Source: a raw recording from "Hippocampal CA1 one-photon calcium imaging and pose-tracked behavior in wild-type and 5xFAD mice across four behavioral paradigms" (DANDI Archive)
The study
A collection for asking how CA1 cells represent place, movement, objects and context across days, genotypes and treatments. A head-mounted miniscope images dorsal CA1 through a GRIN lens while a camera tracks behaviour.

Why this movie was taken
One of many recordings, not chosen for what it shows. A wild-type male, 8 months old, untethered by any task, explores a 44 x 44 cm arena with four fixed objects, day 4 of 4. GCaMP6s brightens as calcium rises in active neurons. Left: fluorescence, fixed contrast. Right: local dF/F above each pixel's 30th percentile, diffuse background removed, black 0 to white +52.6%; field-wide changes show only on the left. One-photon widefield, so out-of-focus light is included. 178 frames, 10 raw frames averaged in each, about 0.34 s apart, 0-59.43 s, starting 539 s into the session; 2.53 µm per pixel. Rigid motion correction; no bleaching correction; lossy compression. Scored: object 3 0.5-1.5 s, object 2 2.6-5.8 s, object 4 11.1-13.7 and 15.8-18.3 s; centre 1.7-20.1, 30.8-35.2, 44.3-53.5 s; corners mainly 25.5-29.7, 35.8-44.2, 54.4-59.4 s. Speed (2 s means) 1-11 cm/s, highest at 34-36 s.

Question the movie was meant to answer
Which cells change in calcium, when, and does this relate to the animal's place, speed or object visits?

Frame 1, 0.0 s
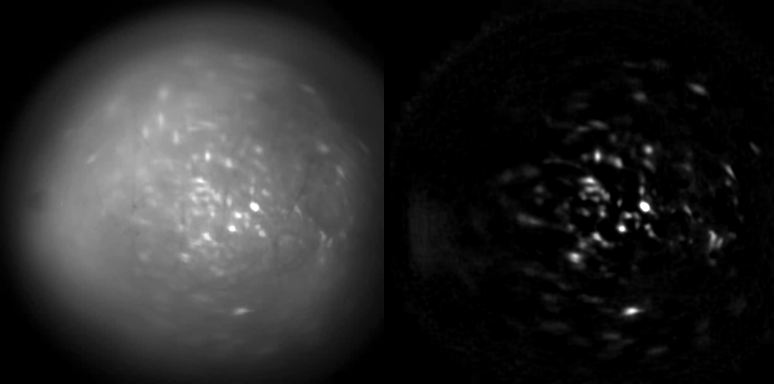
Dorsal CA1 is seen here through a GRIN lens, with GCaMP6s reporting calcium in what are probably mostly pyramidal cells, packed into a thin sheet. When such a cell fires, especially in a burst, voltage-gated channels admit calcium. GCaMP6s brightens within a few hundred milliseconds and here fades over several seconds, so each bright soma records spiking over that window rather than single spikes. The CAG promoter is not neuron-specific; with it, AAV also reaches some presumptive astrocytes [PMC8426581]. In other recordings, many CA1 pyramidal cells fire in place fields and some respond near objects, driven by entorhinal and CA3 input and shaped by local inhibition. After four days the arena and objects are probably familiar, so this minute asks which cells join in as the mouse moves between objects, centre and corners.

At the start, with the mouse in a corner half a second before its scored visit to object 3, a scattered subset of the population already holds raised calcium. Two compact somata near the middle of the field, one of them the strongest, and another toward the lower edge stand out in dF/F, among dozens of weaker cells. Neighbours stay dark, which fits sparse coding, though silent or unlabelled cells cannot be told apart. A diffuse patch at the cell-poor margin is also already raised. Approach-related firing is possible, but one frame cannot show tuning. Elongated signals toward the margins may be lens-distorted somata or processes, and uncorrected bleaching could slightly inflate early dF/F.

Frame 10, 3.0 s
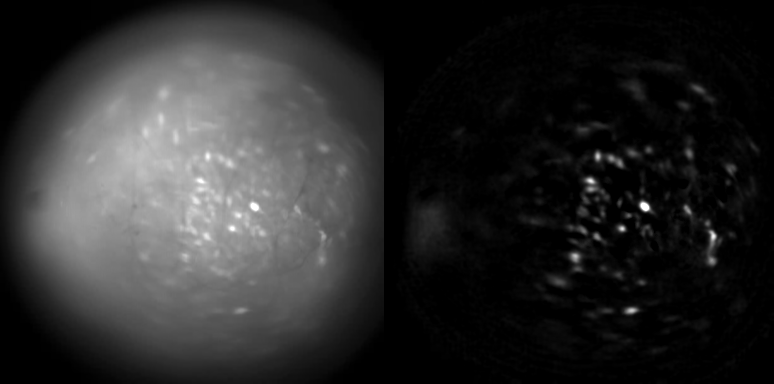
CA1 largely carries its starting ensemble forward as the mouse leaves object 3 and enters the centre, and new cells join mainly once it nears object 2. The second bright central soma and the lower-edge cell fade gradually, each losing about a quarter of its dF/F by 3.0 s, and some weaker cells fade too. Such declines fit firing that has slowed or stopped while calcium is pumped out and GCaMP6s releases it. The strongest soma does not decline at all, so it has probably kept firing across both object visits; that argues against a response confined to object 3. An unusually high resting signal cannot be excluded.

An elongated group near the right margin, already active at the start, extends and brightens around 2.7-3.0 s, as the object 2 visit begins. One visit cannot separate object, place or movement signals, and slight local tissue movement could contribute to changes in these elongated shapes. The diffuse patch at the cell-poor margin climbs steadily over the same seconds, without a matching step at either object.

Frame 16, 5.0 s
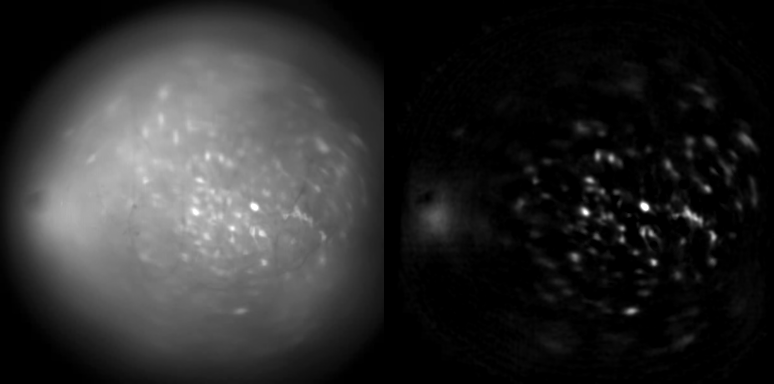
CA1 recruits a new set of active elements while the mouse stays at object 2, so the population keeps changing within a single visit. The strongest central soma holds its signal, which fits continued firing. A soma on the far side of the central cluster brightens from about 4.4 s, another below the strongest soma rises from about 3.4 s, and several cells toward the upper right margin come up later. These staggered onsets suggest position, movement or ongoing network activity rather than one shared object response.

The fastest process-like change is a branched structure between the strongest soma and the right margin, which lights up within about 0.7 s and stays bright as the elongated marginal group fades. Thin curved processes below the strongest soma follow by 4.4-5.0 s. Their shape suggests dendrites, perhaps of an interneuron, or glial processes if those express the sensor, rather than pyramidal somata. The sequence resembles spread toward the centre, but separate activations could produce it.

The largest area of change is the diffuse patch at the cell-poor margin, now about 60% above baseline and roughly 140 µm across. No resolved somata fill it, so it probably reflects neuropil, out-of-focus cells or glia.

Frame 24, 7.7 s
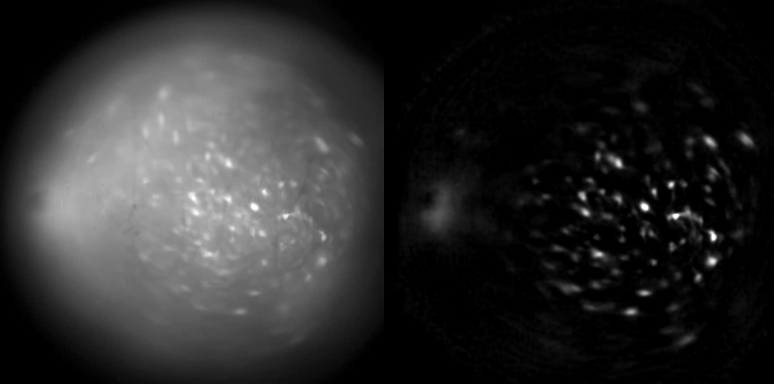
CA1 hands activity to another subset of cells as the mouse leaves object 2 at 5.8 s but stays in the centre. The soma on the far side of the central cluster and the thin processes below the strongest soma dim, while cells below the central cluster rise from about 6.0-6.7 s. Two somata near the right margin also strengthen from 6.0 s, and a cell above the centre brightens by 7.4 s. Onsets spread over two seconds argue against one response to leaving the object. The strongest soma remains bright beyond the visit, further weakening an object-only explanation.

Calcium in the branched structure extends toward the strongest soma between 5.4 and 6.0 s, and its inner end is brightest by 7.4 s. Back-propagating spikes cross dendrites in milliseconds, so this slow sequence favours local dendritic calcium, release from internal stores or possibly glial signalling; separate neighbouring processes remain possible.

The diffuse patch at the cell-poor margin peaks at about two thirds above baseline by 7.1 s and has begun to move inward along the margin. Slow, confined, travelling calcium like this resembles the 'microwaves' reported in CA1 after AAV delivery of GCaMP under the synapsin promoter [PMC11265795]; whether CAG-driven expression causes the same artefact is a guess.

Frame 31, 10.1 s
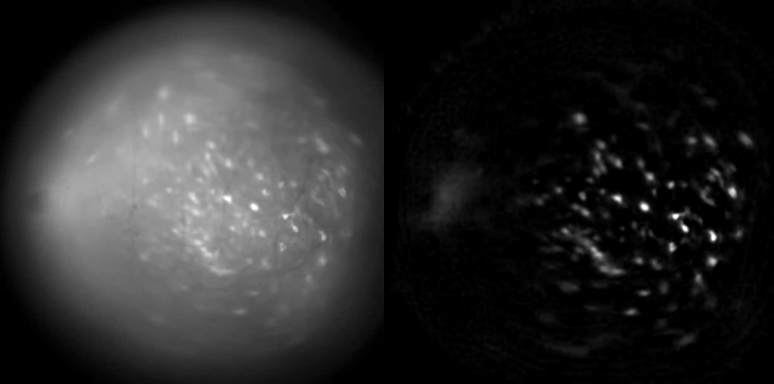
CA1 keeps recruiting cells while the mouse crosses the centre between object visits, so object contact is not needed for this turnover. A soma beside the strongest one and another above it brighten from about 7.7 to 8.7 s, as does a cell at the right margin. A more distant cell above the cluster rises slowly from 8.7 s. These onsets could reflect changing position or movement, or anticipation of object 4, reached at 11.1 s. The strongest soma is still bright.

In the branched structure, calcium rises in a compact body just below the inner end from about 8.1 s and stays high as the outer arm fades. If they belong to one cell, the processes led the body, which again argues against back-propagating spikes; an adjacent soma is equally possible. Below the central cluster, separate spots become a continuous band that lengthens over two seconds. That slow filling suggests overlapping processes, internal calcium release or possibly glia.

The diffuse marginal patch weakens as its peak travels inward, by roughly 55 µm between 7.1 and 10.1 s. At nearly 20 µm/s it moves within the 5-25 µm/s range reported for AAV-related microwaves [PMC11265795], far slower than spike-driven spread.

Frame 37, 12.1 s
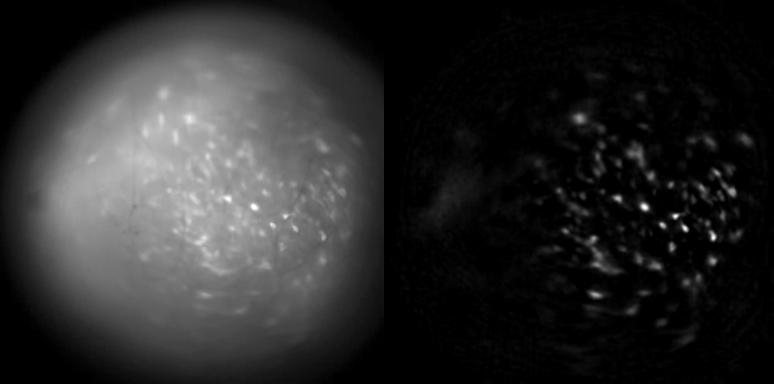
CA1 recruits another subset as the mouse reaches object 4 at 11.1 s. A compact soma between the strongest soma and the branched structure is faint at 11.1 s, then rises steeply by 11.4-11.8 s, as a burst would produce. Its timing fits an object 4 response, but place or slowing on approach would fit equally well; the return at 15.8 s offers a test. A cell toward the lower edge also strengthens, while the soma beside the strongest one dims. The strongest soma persists into a third object visit.

Above the central cluster, a hazy arch brightens gradually from 11.1 s, probably out-of-focus neurites, glial processes or several deeper cells. The diffuse patch that began at the cell-poor margin is now fading as its remains move further inward, down to less than 20% above baseline by 12.1 s. That steady inward drift fits the tail of one travelling event, not a new rise tied to the object. The band below the cluster now brightens in its middle while its far end weakens, so its elements do not rise and fall together.

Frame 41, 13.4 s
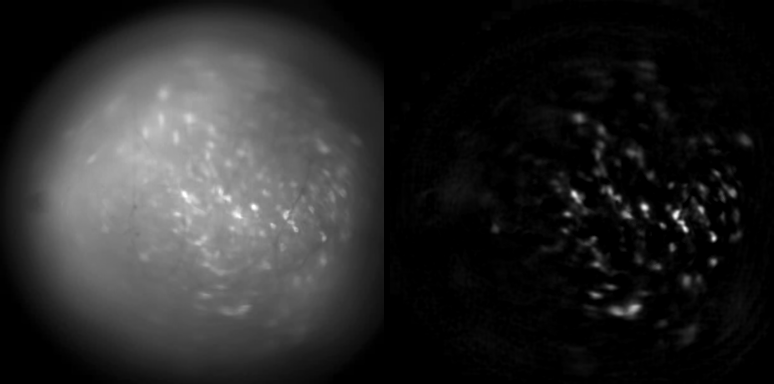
CA1 swaps active cells again while the mouse stays at object 4, so this visit also lacks a single sustained population response. The compact soma that rose on arrival peaked at 11.8 s and has lost about half its dF/F by 13.4 s, before the visit ends at 13.7 s. It probably fired one brief burst on approach, then fell silent or was inhibited. Meanwhile a soma on the far side of the central cluster rises steeply from 12.4 to 13.4 s, and a cell between it and the strongest soma follows from 13.1 s. The strongest soma stays bright but is no longer clearly dominant.

Calcium rises again at the branched structure's inner end from 12.8 s, then links with the compact body below by 13.4 s, favouring connected processes without proving them. A curved element near the lower edge brightens steadily from 12.4 s, probably a process or overlapping cells. The hazy arch and band fade; resting structures keep the same sharpness across the field, so these fades more likely reflect calcium clearing than a general focus shift.

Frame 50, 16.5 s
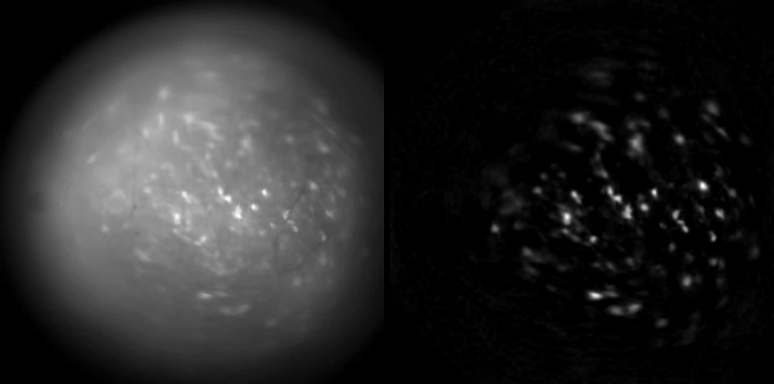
CA1 keeps exchanging active cells as the mouse leaves object 4 at 13.7 s and returns at 15.8 s. The sharpest onset falls between visits: a soma beyond the branched structure, toward the right margin, rises from 14.1 to 14.4-14.8 s and is still bright after the return, so object contact did not start its firing. An elongated cell near the lower edge follows at about 14.4 s. A soma on the far side of the central cluster fades, then its lower neighbour rises steeply between 15.4 and 16.1 s, close to the return; place, movement or object could drive it.

The compact soma recruited on first arrival shows no comparably steep rise by 16.5 s, which weakens a simple object 4 response, although the visit continues and approach direction may differ. A smaller soma nearby brightens instead.

The branched structure's inner end and compact body now dim gradually together, compatible with one connected cell. Hazy patches growing above the centre by 16.1 s are probably deeper cells or neuropil.

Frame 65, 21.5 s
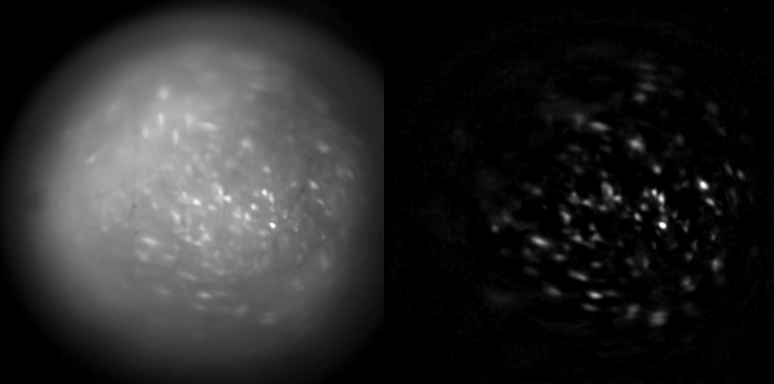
CA1 recruits a strong local group late in the second object 4 visit, and part of it outlasts the visit. A compact soma between the central cluster and the branched structure rises between 16.8 and 17.8 s and is still bright at 21.5 s, three seconds after the visit ends. It sits exactly where the soma recruited on first arrival at object 4 did, so it is almost certainly the same cell, now firing on both visits. That supports an object 4 or nearby place response, although the delay differs: within half a second of arrival the first time, more than a second the second. Its signal holds above its first level for three seconds, so firing was probably stronger or longer this time.

A soma above it and another toward the cluster peak by 18.1 s and then decline smoothly over the next three seconds, as after a brief burst with slow GCaMP6s clearance. The long-persistent central soma, steady until about 14 s, has fallen by more than a third, so its earlier signal was not simply fixed high baseline. The branched structure and its compact body keep fading together.

As the mouse leaves the centre at 20.1 s, elongated cells in the lower field strengthen, some already rising by 19.8 s, consistent with a changing place or movement ensemble. The soma beyond the branches dims, then rises again by 21.5 s, away from object 4.

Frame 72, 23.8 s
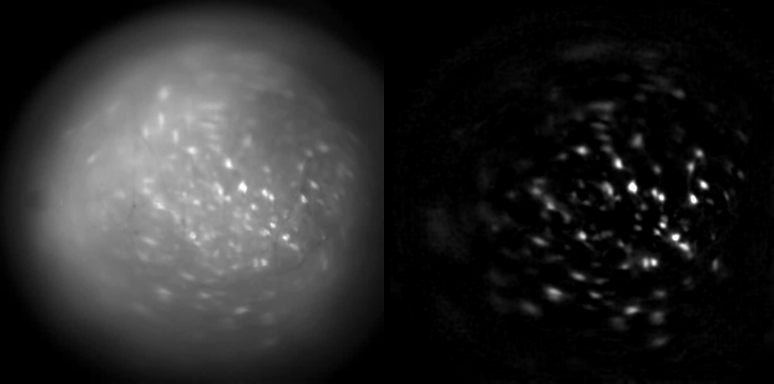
CA1 recruits a strong new ensemble outside the centre and away from scored objects, around a brief corner stop at 21.4-23.0 s. A soma above the central cluster climbs from about 21.8 s. Another, between the cluster and the object 4-period group, is almost dark at 22.2 s, bright by 22.8 s and still strengthening at 23.5 s, as repeated firing would produce. The mouse has slowed to about 2 cm/s by then, so running is a poor driver; place or ongoing network activity fits better.

Recruitment is also stepwise between neighbours: as the compact soma from the object 4 visits dims, a cell just below it rises by 22.8-23.2 s and another beside that by 23.8 s, while a pair lower down brightens one after the other. In other recordings CA1 place fields and object-related firing show no anatomical clustering [PMC12933062], and across this minute neighbouring somata switch on together no more often than chance, so this sequence is probably coincidence.

Near the right margin, a soma brightens from 22.2 s and a thin process leads to it, probably a cell with its dendrite. A curved band beyond the cluster fills more slowly, probably neurites or glia.

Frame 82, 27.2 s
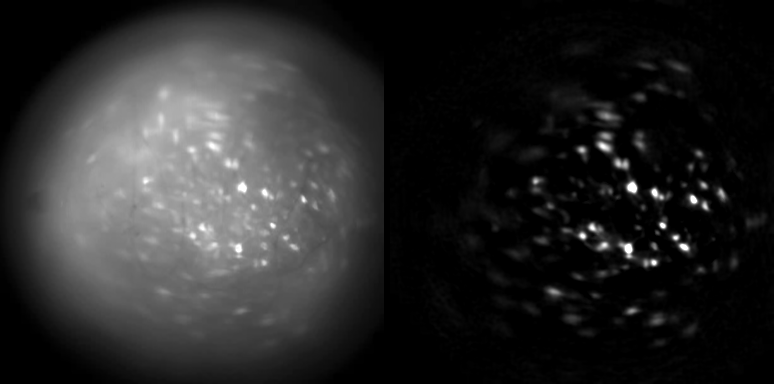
CA1 recruits cells in two steps as the mouse returns to the corners at about 25.5 s. The first precedes the zone: a soma below the central cluster is faint at 23.8 s, climbs by 24.8 s and after a second rise becomes one of the brightest cells by 27.2 s. Elongated cells above the cluster strengthen by 25.5 s. The compact soma that fired on both object 4 visits also rises again at 24.2-25.5 s, with no object scored, so it is not selective for object 4. The second step comes inside the zone: two or three somata on the far side of the climbing cell rise at 26.5-27.2 s, and a twin appears beside the soma just above the brightest one. Onsets on both sides of the boundary fit place, heading or ongoing network activity better than a single corner response. The climbing soma's two-step rise suggests repeated firing.

The stepwise neighbours also turn over: the lower cell peaks near 25 s, then fades. At the right margin, the thin process dims by 25.5 s while the soma at its lower end stays bright. That weakens the one-cell reading, although thin dendrites can clear calcium faster than somata.

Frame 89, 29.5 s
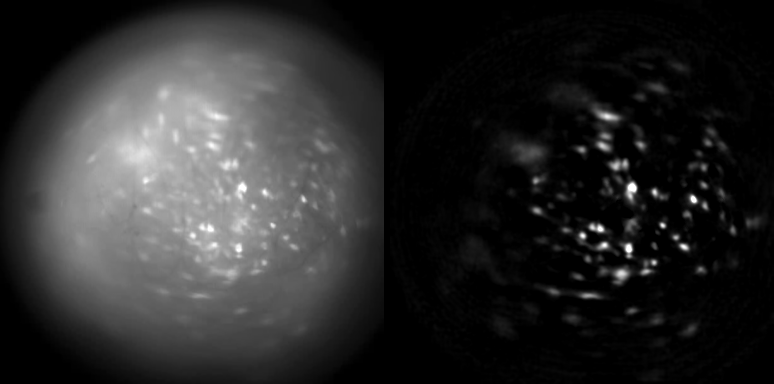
CA1 adds slow, spatially extended calcium signals to its somatic firing while the mouse remains in the corners. From 28.2 s, thin processes brighten just below the brightest central soma, the one recruited at 22.5 s, then a hazy patch farther down the same path follows by 28.9-29.5 s. The soma itself holds level with no matching surge, so this graded sequence suggests local dendritic calcium, neighbouring neurites or possibly glia rather than its spikes. A broad body below the cluster fills by 28.9 s, and a long thin element lights up in the lower field. A diffuse patch in the cell-poor region, separate from the one that travelled in from the margin earlier, also rises from about 27 s. Shared neuropil input could link these changes, but blood flow remains possible.

Somatic turnover continues: the soma that climbed before the corners weakens slightly, as do the stepwise neighbours, while a second cell joins a pair on the cluster's far side by 28.2-28.9 s and several near the right margin strengthen. Unequal timing within one zone again argues against a uniform corner response.

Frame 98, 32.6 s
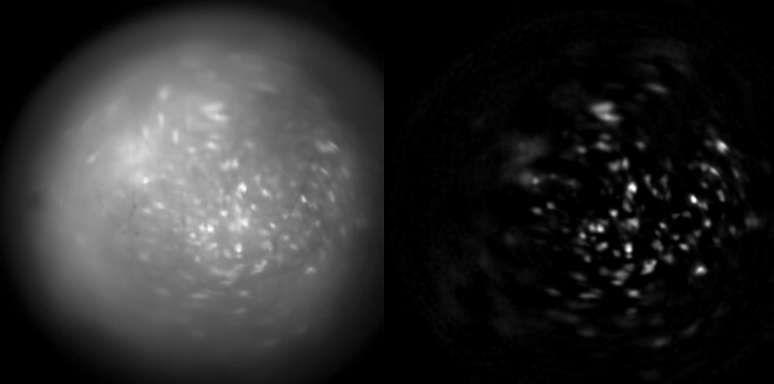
CA1 recruits a new ensemble as the mouse leaves the corners at 29.7 s and enters the centre at 30.8 s, again without object contact. A soma toward the lower right margin is faint until 30.6 s, climbs by 30.9 s and peaks at 31.6 s, and another near the upper right margin climbs more gradually, from 29.5 to 31.6 s. The lower one's sharp rise and slow fade need no more than one burst; the upper one's two-second climb suggests repeated firing. A soma on the far side of the central processes appears earlier, by 30.6 s, so no single boundary signal started them all.

Calcium also extends along the curved path below the brightest central soma by 30.2 s, then the path gives way to compact patches by 32.2-32.6 s. Forked processes beside that soma appear by 31.6 s, and many small cells below them emerge about half a second later. Resting structures keep a constant sharpness through this stretch, so a general refocus is unlikely and shared input is the better reading. The long lower-field element fades, consistent with its calcium clearing.

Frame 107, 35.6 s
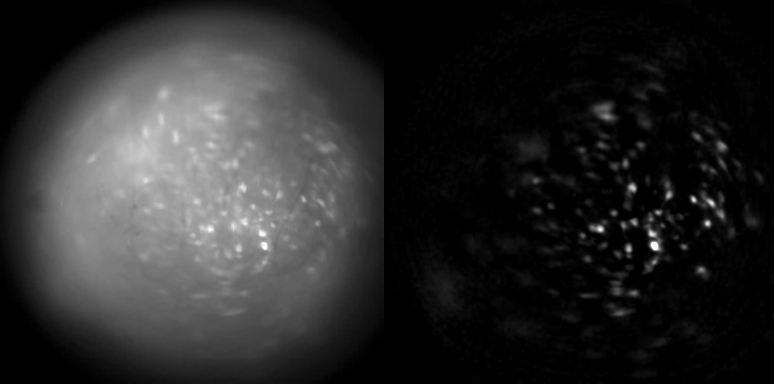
CA1 concentrates activity in a small local group as the mouse reaches its fastest running of the minute, while much of the surrounding ensemble dims. Between the central cluster and the right margin, a soma rises by 33.6 s and is joined by the cell just above it by 34.2 s. The lower one keeps climbing to become the brightest cell by 35.6 s, which fits sustained firing. Both began before the fastest bout and before the mouse left the centre at 35.2 s, and recruitment across the field is no higher than at other times, so place or place modulated by speed is likelier than a population-wide running signal.

Near the right margin, an elongated neighbour of an already bright soma strengthens by 33.6 s. A teardrop-shaped cell with a thin process appears by 34.2 s, probably a soma with its dendrite.

The lower-right soma recruited at centre entry fades from about 32 s, as one burst followed by slow clearance would. Diffuse signal at the far lower margin, already detectable at 32 s, swells to about a third above baseline by 34.9 s. It therefore began before the fastest running; neuropil or a slow travelling calcium event fits better than running-driven blood flow.

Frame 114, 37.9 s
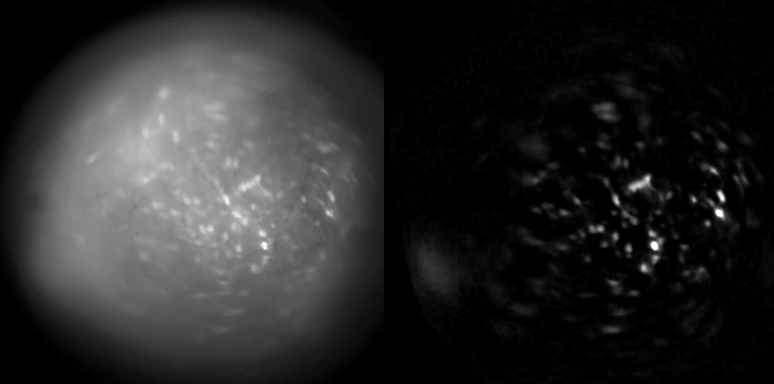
CA1 adds process-like calcium signals to its somatic firing as the mouse enters the corners at 35.8 s. Between the central cluster and the right margin, a compact patch rises by 36.9 s. Signal then extends from it toward the central soma just above the cluster, forming a thick irregular band by 37.9 s. This one-second spread recalls the earlier branched structure and again favours local dendritic calcium, internal release or glia over back-propagating spikes. The soma had been dimming, so it did not obviously drive the signal. A cell with a thin process on the soma's other side also appears by 36.6-36.9 s and lengthens downward. Resting structures keep their sharpness, so a general focus shift is unlikely to explain either.

The brightest running-period soma stays bright past 36 s, weakening a pure speed account, though slow GCaMP6s decay contributes. A right-margin soma climbs from 35.3 s to a peak near 37.6 s and a cell below the brightest one rises by 36.9 s, as a changing place ensemble would produce. The diffuse swelling at the far margin keeps growing after the run and drifts along the margin, roughly 100 µm since 32 s. Growth and slow drift make a travelling neuropil or network event likelier than a running-driven signal.

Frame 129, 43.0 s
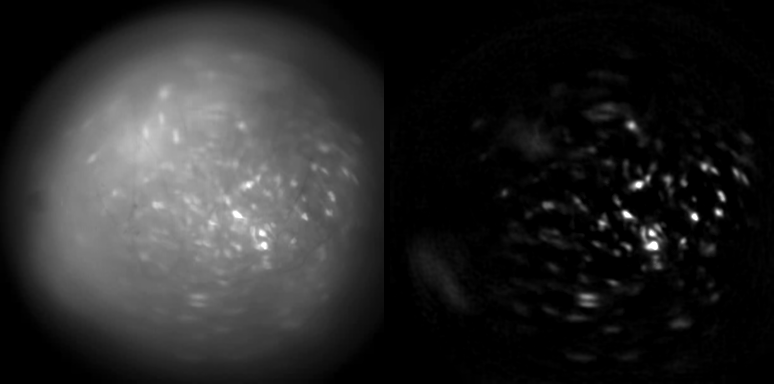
CA1 turns several process-like signals into compact, sustained ones while the mouse stays in the corners. The irregular band condenses by 38.9 s into a bright body at its inner end with a forked process outward, and the body holds its level to 43.0 s while the fork fades. Likewise, a soma lights up by 38.9 s at the lower end of the thin process beside it, and haze above gives way to a compact cell by 41.3 s. Curved processes around the brightest running-period soma appear by 42.3 s, just before the cell above it strengthens. Such repeated process-then-body order suggests local dendritic calcium preceding somatic firing, or astrocyte-like signalling if glia express the sensor; overlapping cells remain possible.

The running-period soma does not decline for seven seconds after the run and even edges up near 38.6 s, whereas cells in this field typically lose most of their signal in 4-8 s. Slow GCaMP6s decay cannot explain it, so firing probably continues. A soma inside the right-margin group rises at 40.3-41.3 s, and a lower-field pair by 43.0 s, so turnover continues within the corners. The diffuse far-margin swelling peaks near 38.9 s and then fades.

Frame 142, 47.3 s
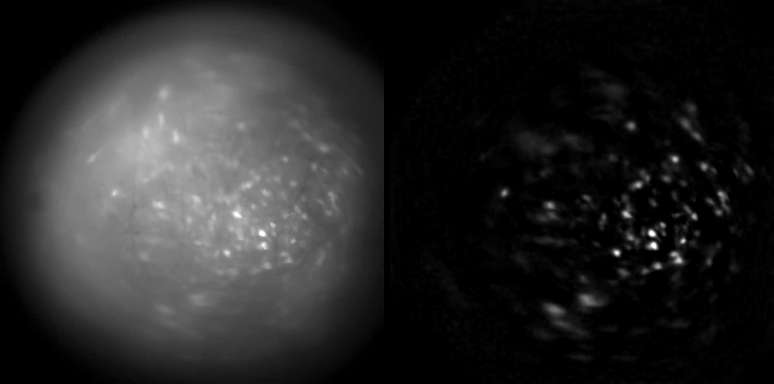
CA1 recruits a new set of cells around the move from corner to centre at 44.3 s, again without object contact. A soma below and to the cluster side of the running-period pair rises by 43.6 s, before the crossing, and an isolated cell at the edge of the cell-poor region is bright by 44.3 s. The compact soma that fired on both object 4 visits also brightens strongly at 43.0-44.0 s while the mouse is in a corner, so it is not selective for that object. Two more between the pair and the right margin strengthen by 45.0-46.7 s. This spread fits overlapping place fields, movement signals or ongoing network activity better than a boundary response.

The running-period soma declines only slightly from 45 s, and its upper neighbour matches it by 46.0 s; both remain among the brightest cells. The curved processes around them fade, so they could belong to either cell.

In the cell-poor region, diffuse calcium swells to 44.3 s, then fades, possibly reflecting neuropil input or blood flow. The lower-field pair gives way to broad, hazy bodies by 46.7 s as right-margin somata weaken, without a change in the sharpness of resting structures.

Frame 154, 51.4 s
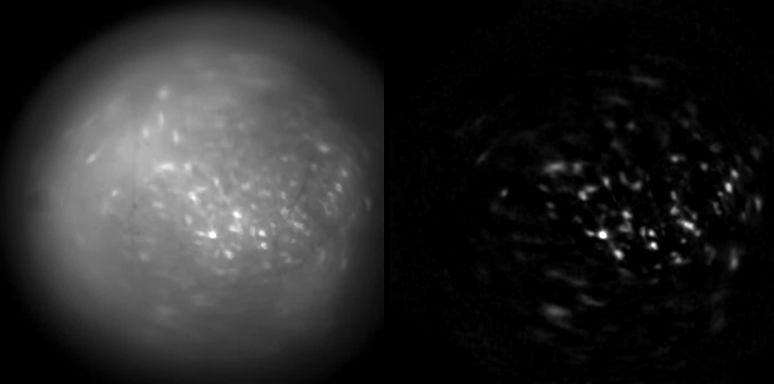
CA1 first loses part of its ensemble, then recruits a new one, while the mouse stays in the centre with no scored object visit. To about 50 s, the isolated cell beside the cell-poor region and one of the broad lower-field bodies dim. A soma on the cluster side of the running-period pair then rises through 49.7-50.4 s, is bright by 50.7 s and is the strongest by 51.4 s, as a burst followed by continued firing would produce. The soma just below it was already active and changes little, so the surge is cell-specific. Entering a place field within the centre is a possible cause, though speed, direction or ongoing network activity could contribute.

A faint process crosses that soma's site at 50.0 s, but its ownership is uncertain. By 51.4 s, elongated cells above the cluster and a bar-shaped cell toward the right margin strengthen, while the upper member of the pair fades more than the lower, which is still well above its baseline. Resting structures neither sharpen nor blur here, so these changes are probably calcium rather than refocusing.

